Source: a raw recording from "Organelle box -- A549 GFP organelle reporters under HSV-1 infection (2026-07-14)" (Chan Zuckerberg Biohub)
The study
Live A549 human lung adenocarcinoma cells, each well carrying one GFP-tagged organelle marker, are left uninfected or infected with mCherry-tagged herpes simplex virus 1 (HSV-1) at MOI 3 and imaged on a spinning-disk confocal.

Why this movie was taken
It is one of 32 infected fields (wells C6, D6) filmed with this marker, alongside 17 uninfected fields (A6, B6), as part of a survey of organelles during infection; it was not chosen for what it shows. Four panels of one field: top left, GFP-tagged ATP1B3 (plasma membrane marker), maximum projection that may not span the cells' whole depth; top right, label-free phase, one plane; bottom left, the virus's mCherry, which fills infected cells, one plane; bottom right, Hoechst (DNA), one plane. Six frames, at 0, 3, 6, 9, 12 and 15 h after virus was added; cells can move, divide or detach unseen between frames. 0.351 µm per pixel. Fluorescence is shown with gamma 0.7 and fixed contrast; the brightest parts can saturate. No correction for bleaching, drift or focus.

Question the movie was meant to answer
Do the plasma membrane marker, cell shape, nuclei and viral mCherry signal change over 15 h after HSV-1 is added, and if so when and in which cells?

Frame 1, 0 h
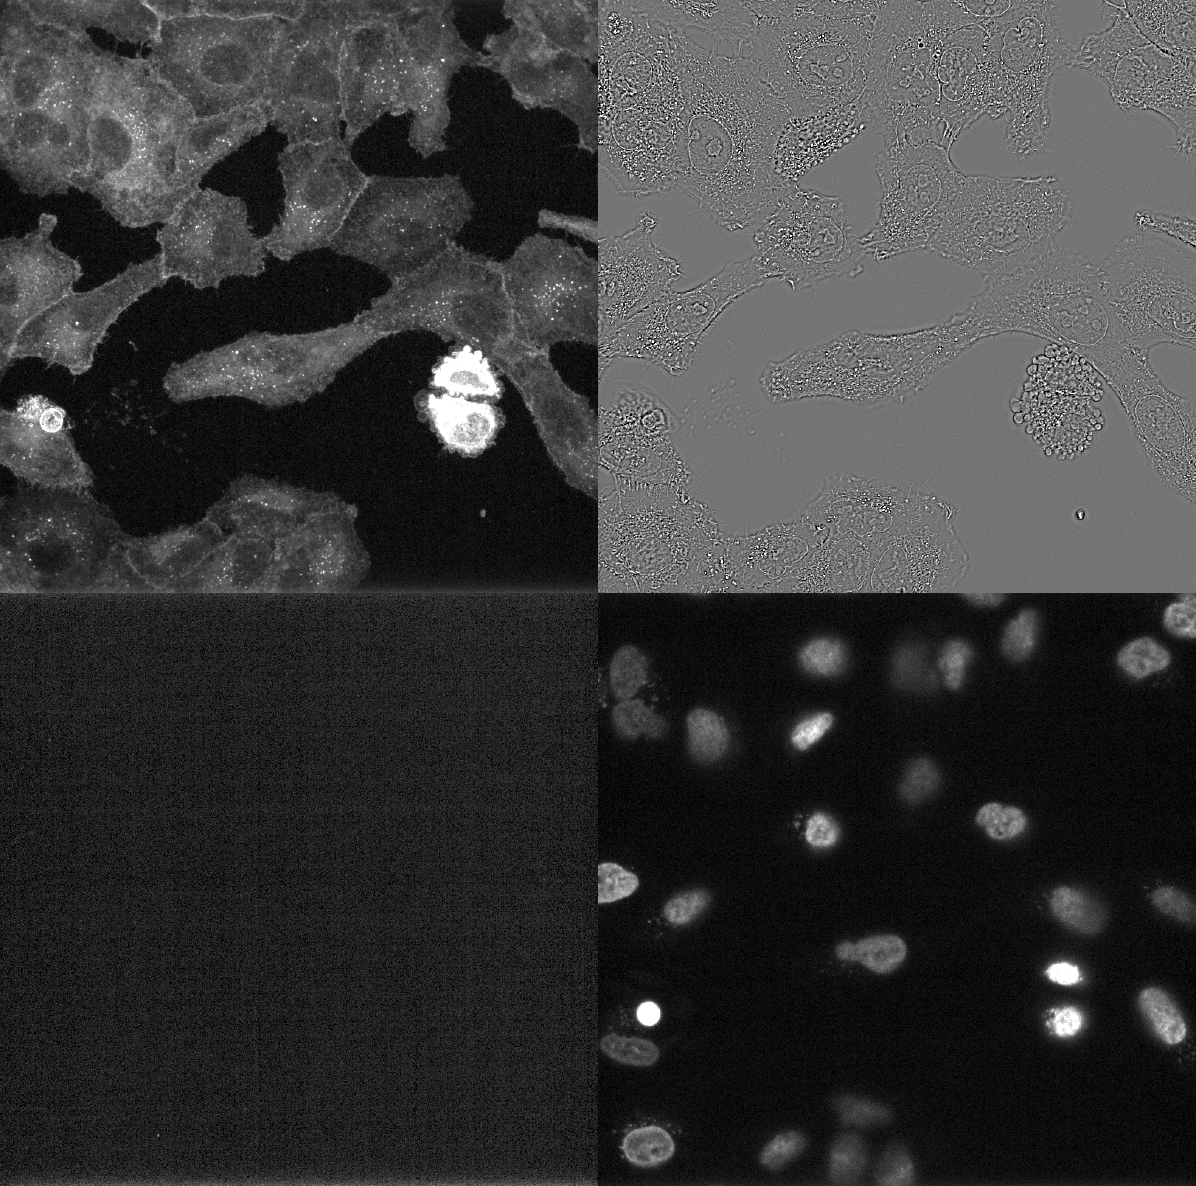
These A549 lung carcinoma cells carry GFP on ATP1B3, the β3 subunit of the Na⁺/K⁺-ATPase. The β subunit helps the catalytic α subunit fold, leave the ER and reach the plasma membrane, where the pump exports three Na⁺ for every two K⁺ it imports, sustaining ion gradients and cell volume. HSV-1 must fuse with a cell membrane, send its capsid to the nuclear pores and express its genes in the nucleus, so the experiment asks when viral expression appears and whether membrane, shape and nucleus change with it.

At 0 h no cell shows viral mCherry above noise, as expected before expression; this cannot tell us which cells have taken up virus. Most cells are spread and adherent in loose islands, with ATP1B3 outlining their contacts and fringed free edges. Its bright cytoplasmic dots are probably endosomes, lysosomes or secretory carriers. Most nuclei are oval with textured chromatin, and phase shows nucleoli.

Two abutting rounded cells, blebbing and rich in ATP1B3, each hold compact DNA; they are probably daughters finishing division, though apoptosis is possible. A smooth, condensed DNA ball inside an ATP1B3-ringed body at the left is probably an apoptotic corpse. Such baseline rounding and death cannot be credited to viral replication.

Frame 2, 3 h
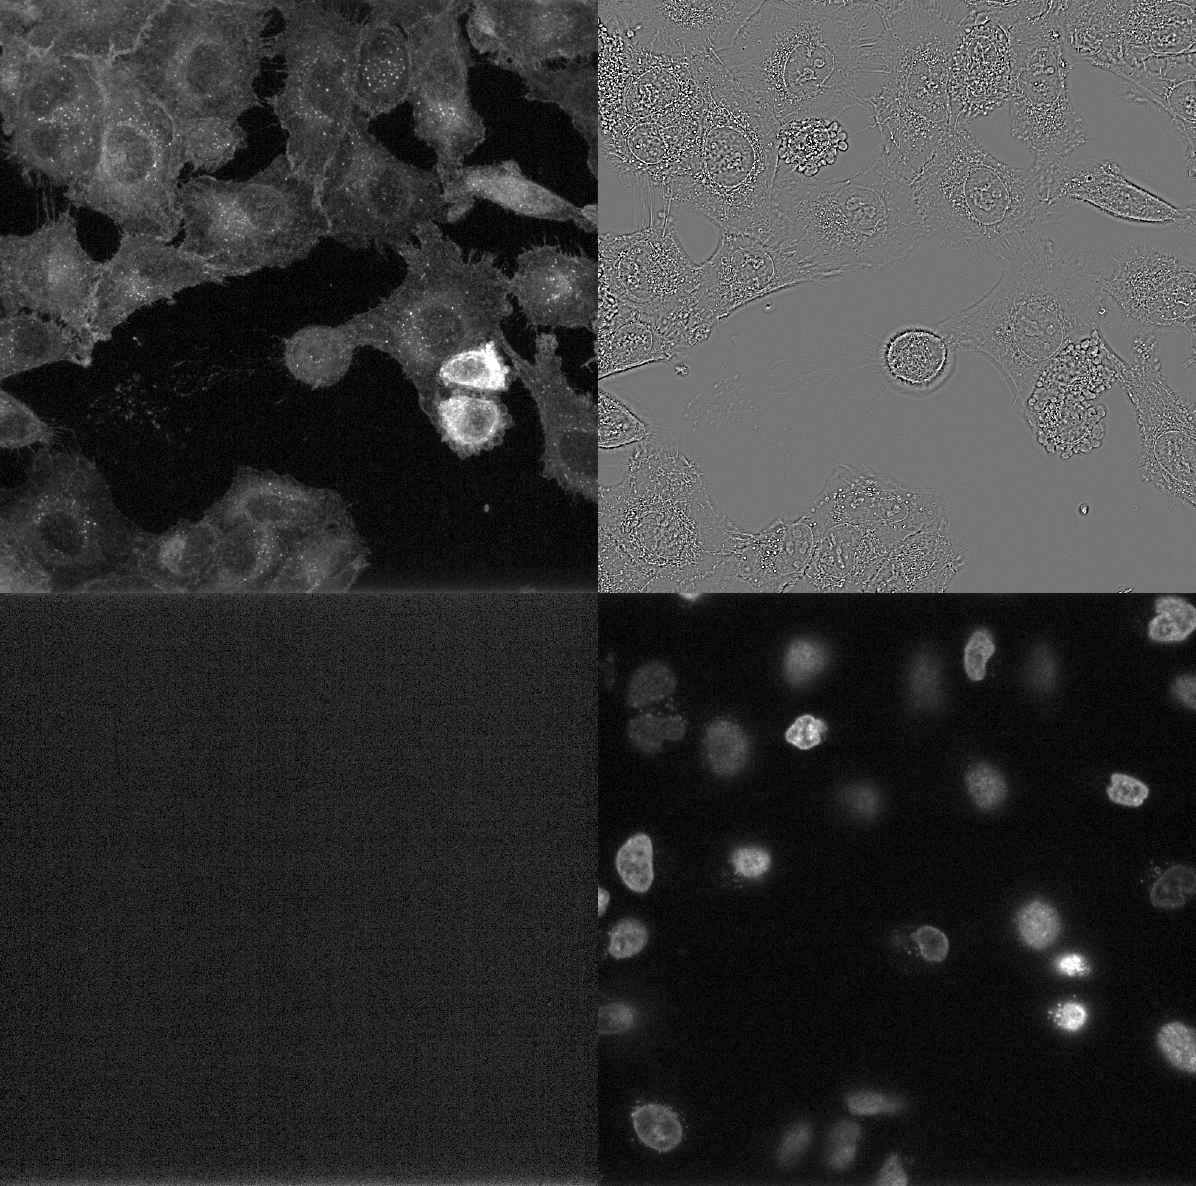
Infection, if under way, is still hidden: no cell shows viral mCherry above noise at 3 h. In other HSV-1 infections immediate-early genes are already active by now, but the reporter may be expressed later, or its mCherry may still be maturing.

The cells have nonetheless moved and changed shape. The long cell in the central gap has pulled in its body and rounded up, leaving fine ATP1B3-positive threads, probably retraction fibres, where it had been attached. Its nucleus shows a Hoechst-bright rim and no mitotic chromosomes, so contraction or lost adhesion fits better than mitosis; an early viral effect is possible but unproven. A granular cell in the upper island has also compacted and now blebs.

The abutting pair remains rounded and blebbing with compact DNA. Daughters would usually have begun respreading within 3 h, so I now favour stress or death over normal division. The condensed DNA ball is gone, probably detached or cleared. Elsewhere cells remain spread, though several contacts look more ragged.

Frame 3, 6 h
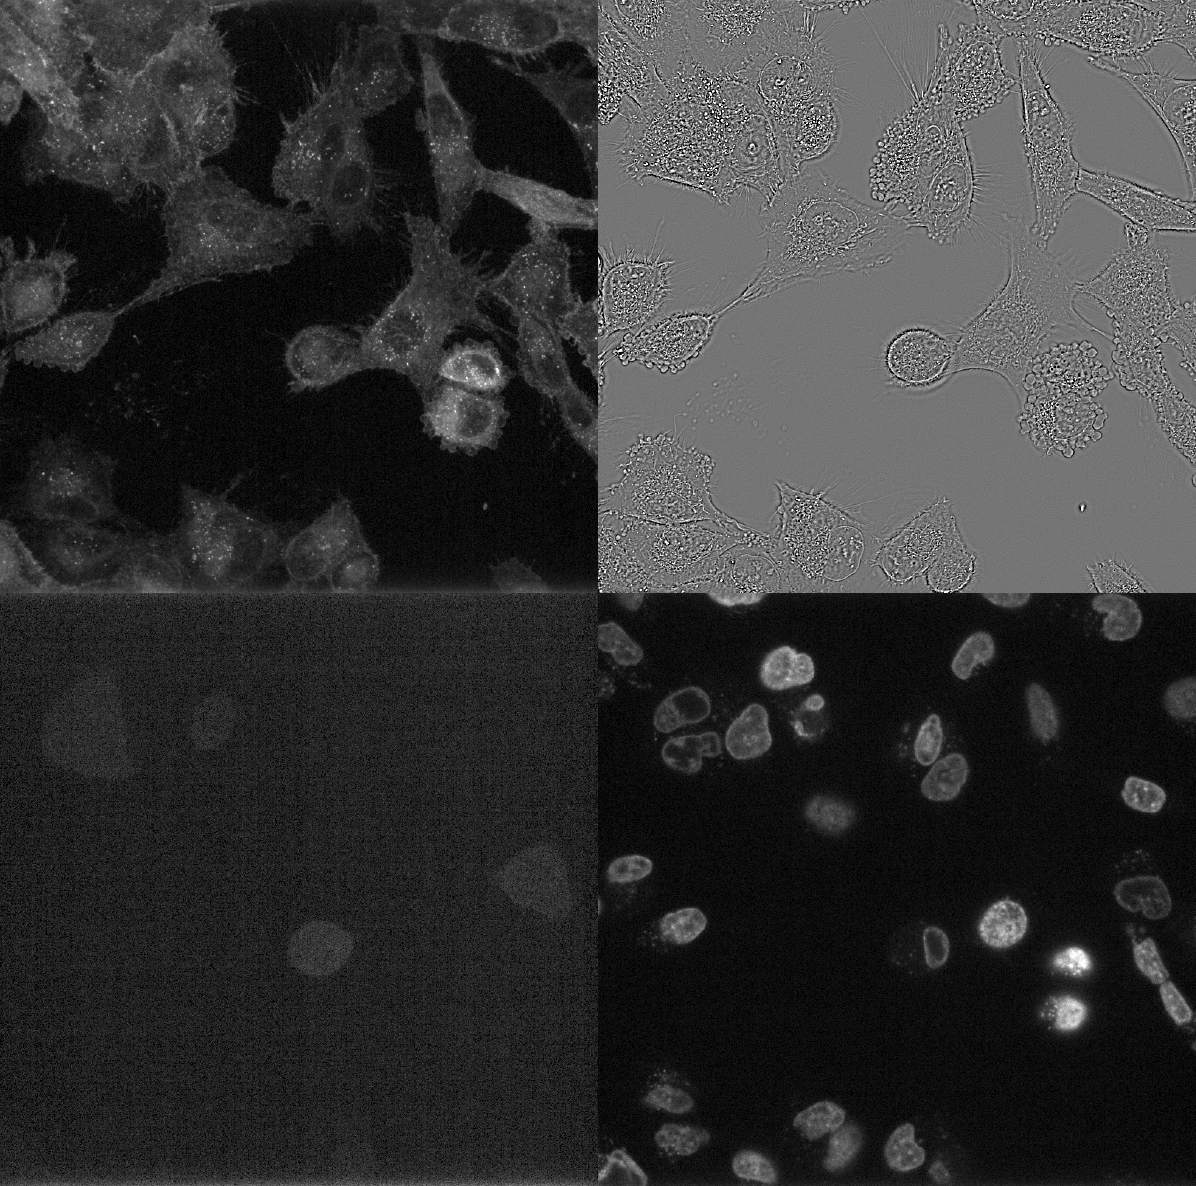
Viral gene expression is now visible: four cells, a small minority, carry faint mCherry above noise. They are the large cell with two nuclear profiles in the upper-left island, a compact neighbour (probably the cell that blebbed at 3 h, now smooth-edged), the rounded cell in the central gap and one at the right edge. The same cells show the most altered nuclei, with Hoechst dim inside and concentrated at the rim. HSV-1 replication compartments are known to expand and push host chromatin outward (PMC6832731), so that is the probable cause, although the two-profile cell's DNA was already dim at 0 h. The gap cell's rim was already visible at 3 h, so its rounding then now looks more likely to be an early viral effect than I allowed.

The islands have also pulled apart: mCherry-negative cells narrow, lose contacts and leave ATP1B3-positive retraction fibres. Cells in uninfected fields have instead spread and nearly closed their gaps by 6 h, so retraction goes with virus in the well even where no reporter shows. Some of these cells may be infected but not yet reporting; others may respond to infected neighbours.

ATP1B3 is falling too. Its typical signal over cells is about 54% of the 0 h level, against 75-79% in uninfected fields, and mCherry-negative cells share the loss. Reduced synthesis under viral host shutoff may contribute. The blebbing pair remains mCherry-negative, giving no support for viral death there.

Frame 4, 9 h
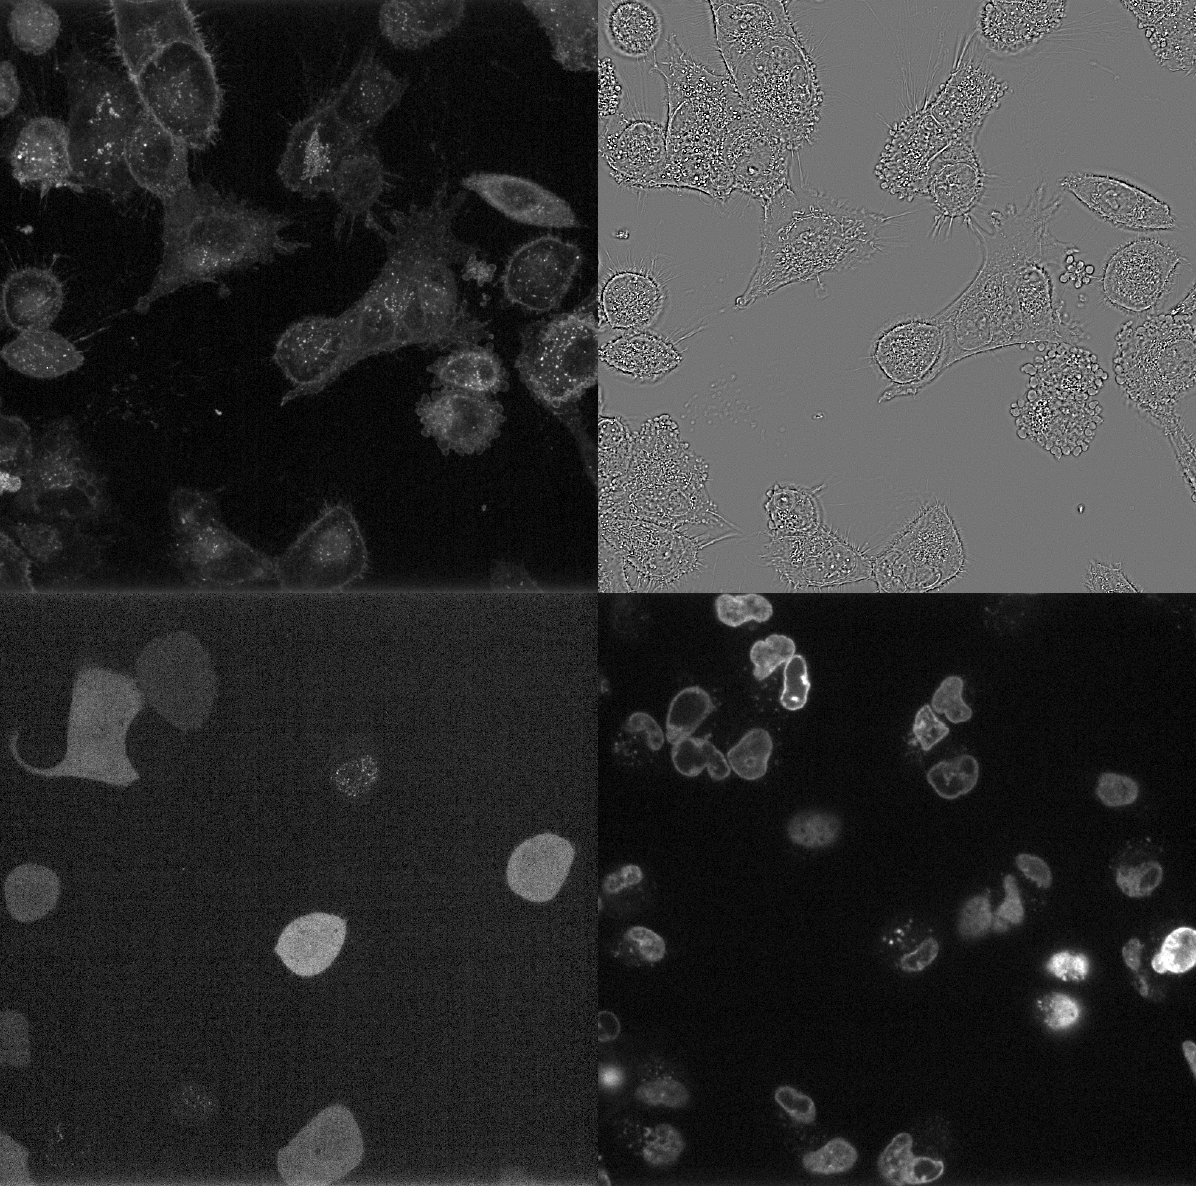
Viral expression is building within cells and starting in more of them: about eight now carry diffuse mCherry, up from four. The gap cell, the large upper-left cell and the right-edge cell are much brighter than at 6 h. A rounded cell at the left and one in the lower group were negative then, which supports staggered onset. Two other cells show mCherry specks with at most a faint haze, over nuclei with marginated chromatin; these could be an early or aggregated form of the reporter, or autofluorescence.

In the upper-left island, the compact positive cell of 6 h has given way to a much larger one: a single ATP1B3 outline filled with mCherry now encloses two nuclei, one of which lay in a negative neighbour before. Viral glycoproteins can fuse cells, so fusion is possible, but overlap or engulfment would look similar in these views.

The right-edge cell has changed from angular to round, consistent with viral disruption of cytoskeleton and adhesion. ATP1B3 still outlines infected cells but is clearly being lost: its typical signal over cells is about 38% of the 0 h level, against 73-77% in uninfected fields. Several mCherry-negative cells have also rounded or detached, so rounding alone does not identify reporter-positive cells.

The mCherry-negative territory beside the gap cell held one large speckled nucleus and now holds three, two of them abutting. Unseen division could supply some and inward migration the others. The blebbing pair remains mCherry-negative.

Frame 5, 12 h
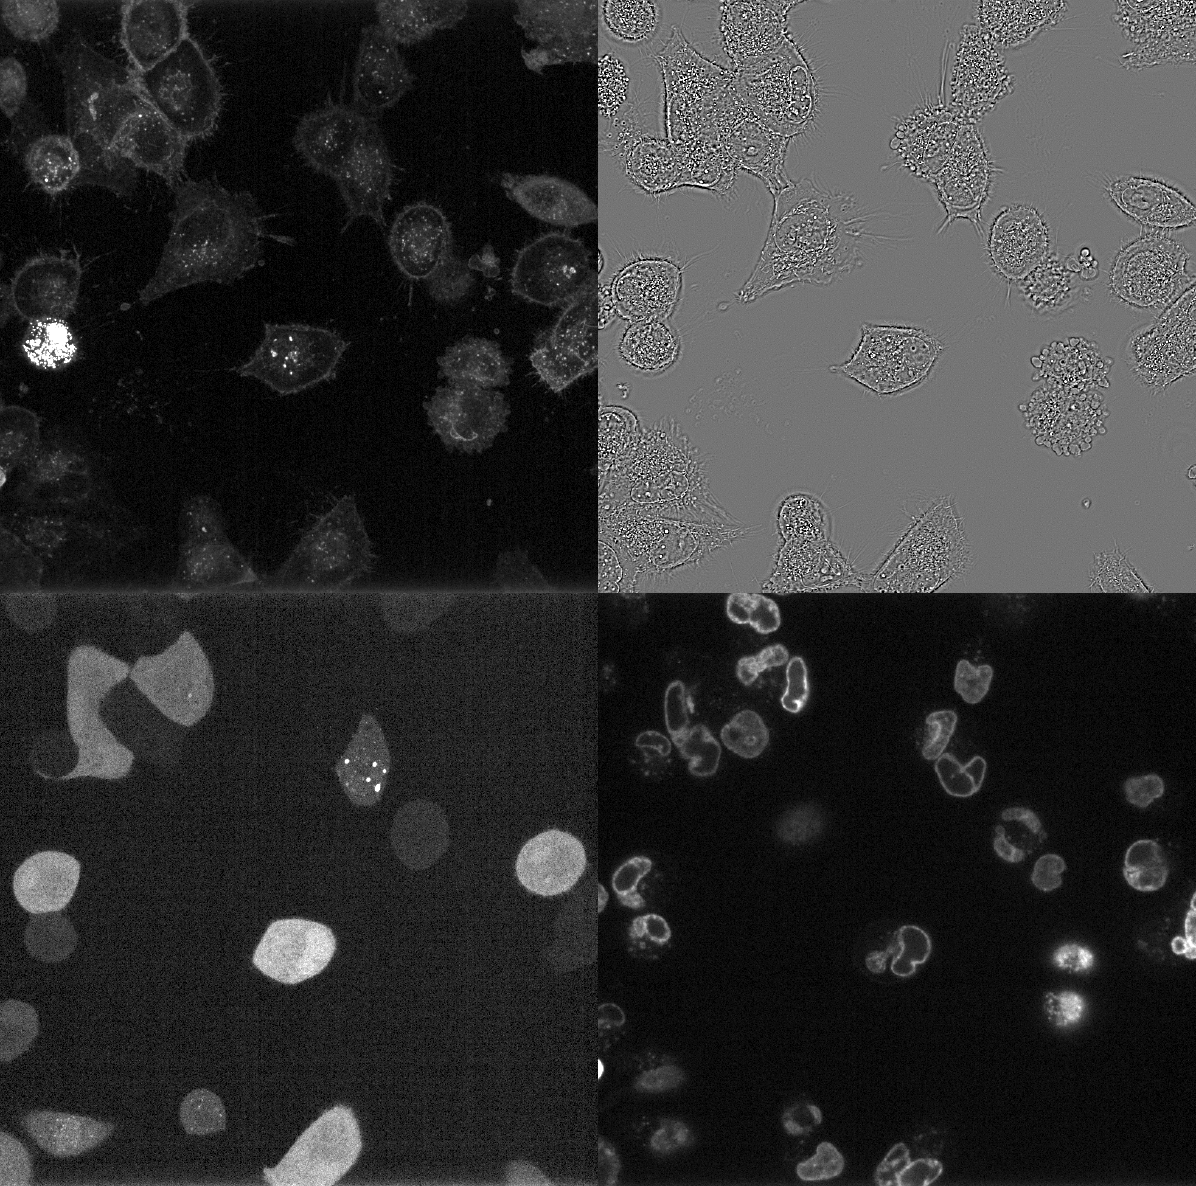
Viral expression has spread to roughly twice as many cells as at 9 h and keeps rising in those already positive, so onset is staggered by hours. Even the small round cell beside the upper-left island, dark at 9 h, is now just above background. Both speckled cells carry diffuse mCherry, one with larger bright aggregates, so their specks were more likely early or aggregated reporter than autofluorescence.

The spread cell territory beside the gap cell has collapsed into two compact cells. The larger has rounded, with faint mCherry and chromatin pushed into peripheral patches, consistent with viral disruption of adhesion and nuclear structure. The gap cell does the opposite: round at 6 h, it has flattened into a broad, cornered shape while its mCherry climbed, so rounding is not a one-way step. Its nucleus is larger with a thin Hoechst rim and dim interior, as expected if replication compartments are expanding, and mCherry there is about 1.2 times the cytoplasmic level, having been equal at 9 h.

ATP1B3 still marks infected cell edges as its overall signal falls further, but the gap cell has larger internal ATP1B3 puncta. The lower cell of the left pair has rounded, become faintly mCherry-positive, acquired a chromatin rim and filled with saturating puncta. Endocytosis or blocked secretory traffic could explain this; so could death-related autofluorescence. The blebbing pair remains mCherry-negative.

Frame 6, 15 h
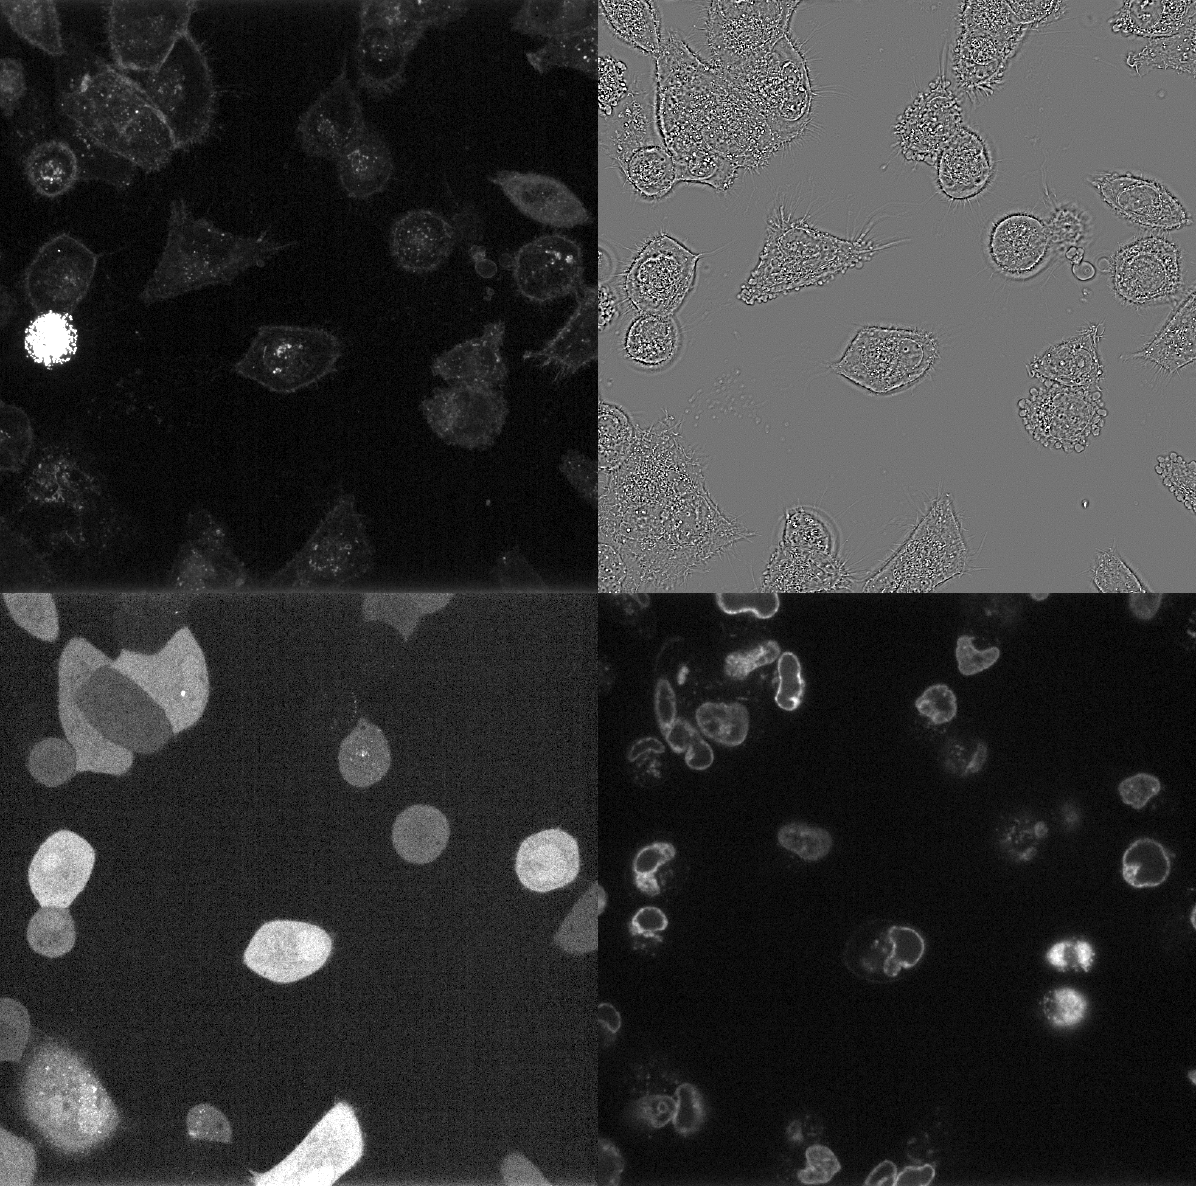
Viral expression now intensifies in cells that had already switched on, with little new onset. The small round cell beside the upper-left island, barely above background at 12 h, is clearly positive, and the island's faint middle cell has brightened and spread. In the gap cell mCherry is still about 1.1 times stronger over the nucleus than the cytoplasm, inside a thin chromatin rim, so the reporter keeps entering or being retained there as replication compartments probably fill the interior.

The clearest change is in the lower-left group. At 12 h a positive cell lay against a negative one with a visible border; now one mCherry-filled outline encloses two abutting nuclei and the border is gone. This suggests fusion, although late expression in the upper cell plus overlap remains possible.

Adhesion keeps failing in some positive cells. The speckled cell has rounded, leaving a beaded mCherry-containing thread, while its large aggregates have shrunk, dispersed or left the focal plane. The round cell beside it has brightened and its chromatin is now sparse and patchy, though rounding may have shifted focus. Its mCherry-negative neighbour has shrunk among blebs, probably dying.

ATP1B3 still outlines the gap cell, with internal puncta near its nucleus, but the typical signal over cells is down to about a quarter of the 0 h level.

The blebbing pair's upper cell has lost most blebs and extended a tapered edge, which argues against death, yet its compact DNA now forms two dense lobes; both cells remain mCherry-negative.

